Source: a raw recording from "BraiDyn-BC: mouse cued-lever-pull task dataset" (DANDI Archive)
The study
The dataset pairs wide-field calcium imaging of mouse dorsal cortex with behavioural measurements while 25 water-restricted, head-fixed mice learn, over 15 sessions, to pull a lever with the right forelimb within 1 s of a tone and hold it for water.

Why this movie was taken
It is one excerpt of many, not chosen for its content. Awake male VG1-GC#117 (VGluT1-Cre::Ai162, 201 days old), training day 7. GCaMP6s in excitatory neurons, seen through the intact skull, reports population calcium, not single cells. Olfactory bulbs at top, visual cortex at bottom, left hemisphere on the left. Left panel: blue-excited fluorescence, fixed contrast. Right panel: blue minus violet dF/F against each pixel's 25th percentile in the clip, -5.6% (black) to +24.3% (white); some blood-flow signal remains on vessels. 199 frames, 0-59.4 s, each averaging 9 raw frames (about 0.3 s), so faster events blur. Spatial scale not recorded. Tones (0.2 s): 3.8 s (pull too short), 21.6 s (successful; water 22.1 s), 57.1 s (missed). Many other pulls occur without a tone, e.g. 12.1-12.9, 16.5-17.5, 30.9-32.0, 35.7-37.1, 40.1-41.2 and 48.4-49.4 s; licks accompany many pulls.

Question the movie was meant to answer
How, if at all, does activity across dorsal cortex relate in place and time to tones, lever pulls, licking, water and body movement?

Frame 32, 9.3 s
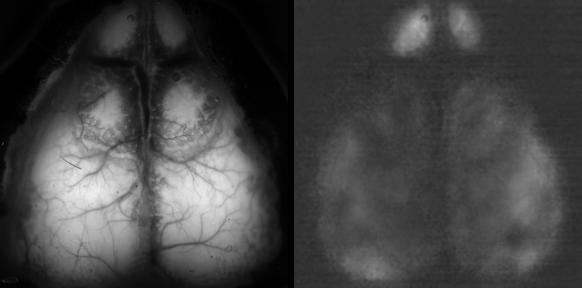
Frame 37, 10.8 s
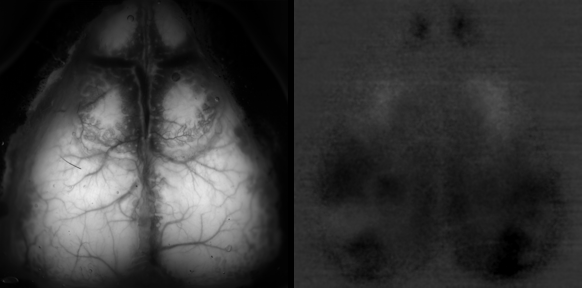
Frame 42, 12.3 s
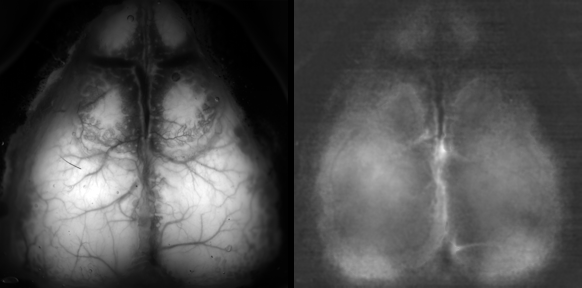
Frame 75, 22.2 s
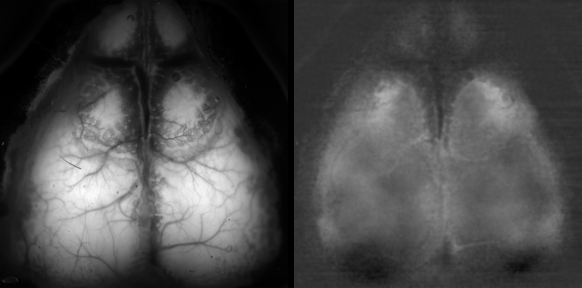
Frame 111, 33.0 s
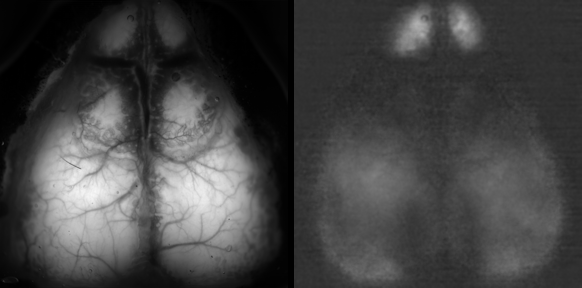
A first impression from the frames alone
Nearly opposite cortical maps precede two pulls. Seen: at 21.9 s, at or just before the tone-associated pull, anterolateral frontal strips are bright on both sides while the medial islands are dark and visual cortex is at its floor. At 27.0 s, just before the untoned pull at 27.3 s, the medial islands are lit while frontal and lateral cortex are dark. Visual cortex is low in both. Inference: the same action may be launched from different states, such as an orofacial or expectant state and a postural, forelimb-first state. Residual activity from the preceding bout may explain the medial glow at 27.0 s.

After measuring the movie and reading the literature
Two pulls start from contrasting cortical maps
Just before one lever pull the outer front of the mouse's cortex was active, and just before another a patch nearer the middle was weakly active instead; across six clips the balance moved from front towards middle around 43 of 44 pulls, the second of these pulls being the exception, so the pair looks like ordinary variability rather than two ways of launching a pull.

The tests that would identify a cause (face and limb video, raw-rate frames, whole-session clustering) could not be run. What follows concerns 44 to 47 isolated pulls in six one-minute clips from five mice.

Two pulls in the main clip start from different maps. Before the 22.1 s pull, anterolateral frontal strips are bright (4-9%) and the medial somatosensory islands slightly below baseline. Before the 27.3 s pull the islands are weakly lit (about 3%) and frontal and lateral cortex are dark. Image motion and repeated frames are excluded. 'Dark' is relative to a baseline drawn from this minute. Visual cortex is low in both, so over all cortex the maps are nearly uncorrelated (-0.10); they are opposed only without it (-0.70 for pre-pull means). Random frames between pulls include pairs just as opposed.

The frontal strips light 0.6 s before the tone, so their onset was not a tone response. Similar maps precede uncued pulls in another mouse, and cue status did not separate pulls (p = 0.11).

The firmest regularity is a shift of balance from frontal towards medial around the pull: 43 of 44 pulls. Frontal dominance beforehand is less reliable, 35 of 44, and exceeds quiet periods in only four of six clips. The 22.1 s map is a strong example of this pre-pull direction. The 27.3 s pull is the one exception.

Why it is the exception is unresolved. Residual activity from the preceding bout is plausible, since medial activity was still falling, but several measurements go against it: its map resembles other post-pull tails only weakly, and neither time since the last pull nor that pull's duration predicts the pre-pull index. Failure of the balance to return before the next pull followed 4 of 45 bouts, including a short one. A similar medial map at 56.4 s preceded no pull for about 2 s.

So 'different starting states' is seen, in the weak sense of ongoing variability. Distinct orofacial and forelimb-first launch states are untested as to mechanism and have no support here from cue status. I put ordinary variability around a frontal-to-medial shift at about 70%, and carry-over as the reason for 27.0 s at about 35%.

The nearest paper opened, PMC9671502, already describes structured, variable widefield activity before self-initiated pulls. The source paper reports reduced variability after pull onset and plots averaged pull-aligned maps that may show the shift. What remains is one contrasting pair: a new case of a known kind, of low interest.

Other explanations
1. Cued versus uncued launch state, 0.1. Against: the frontal strip starts before the tone; uncued pulls at 7.4 and 53.1 s in VG1-GC#52 have it as strongly (index 11.0, 7.6; its cued pull 7.5); the cued pull at 4.7 s here lacks it (-1.1). 14 cued versus 29 uncued: 0.64 versus 0.40 SD, p = 0.11, pulls not independent, and cued pulls come unevenly from mice.

2. Covert face or whisker movement, or tone anticipation, drives the 21.0 s strip, 0.4 as a contributor, compatible with the main explanation. For: anterolateral location; right-lateral patch at 21.3 s; tones due 3-4 s after a trial or premature pull. Against: no lick contact until 22.2 s and body movement 0.3. The deciding test needs the face video, which is not available here.

3. Distinct postural, forelimb-first state at 27.0 s, 0.07. For: 27.3 s is a true outlier among 44 pulls. Against: a single case; the map recurs at 56.4 s with no pull for about 2 s; medial-dominant windows below -0.9 SD occur between pulls in 10% of quiet windows here and up to 41% in another clip. No limb or posture video available.

4. Blood-flow, motion or baseline artefact creating the contrast, 0.05. Against: area-shaped maps, blue-only agreement, no shift. Violet not separable.

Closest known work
Nearest: PMC9671502 (opened, passages). Widefield calcium before self-initiated lever pulls in mice: structured activity seconds ahead, single-trial variance changing seconds before (decrease in five mice, increase in one), convex-hull measure of pre-pull activity space. Same: variable cortex-wide state before lever pulls. Differs: uncued task; decoding and variance, not single contrasting maps. Left as new: only a description of one contrasting pair and the 43-of-44 frontal-to-medial shift in these clips.

PMC12307678 (opened, passages): same dataset; plots pull-aligned traces and maps and reports lower variability after onset. The shift may well be visible in Fig. 7c, which I could not see.

PMC13738511 / PMC13746218 (opened, abstract-length text only): phase of a resting rotational cortex-wide mode at cue time predicts pulling. Same: ongoing phase before a lever response. Differs: cued response prediction; its spatial mode could not be compared.

PMC6510533 (not opened, abstract): ongoing bilateral fluctuations account for much sensory-response variability; no lever pulls.

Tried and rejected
Whole-cortex anticorrelation: -0.10. Tone-evoked frontal onset: timing against. Cue as separator: p = 0.11. Gap or previous pull duration as explanation: rho 0.17 and -0.12, not significant. 27.0 s as a plain post-pull tail: weak, r at most 0.32. Lingering contrast as unique to the long rewarded bout: 4 of 45 bout ends show it. Unusual opposition: random between-pull frames match it. Two clusters: 11 maps give PCs of 63, 17, 8, 6%, PC1 led by the 48.4 s pull and PC2 by the 22.1 s pull; too few for a formal test, so not run. Motion and repeats: excluded. Not possible here: face video, raw frame rate, violet channel, whole-session clustering. ROIs hand-placed per mouse.

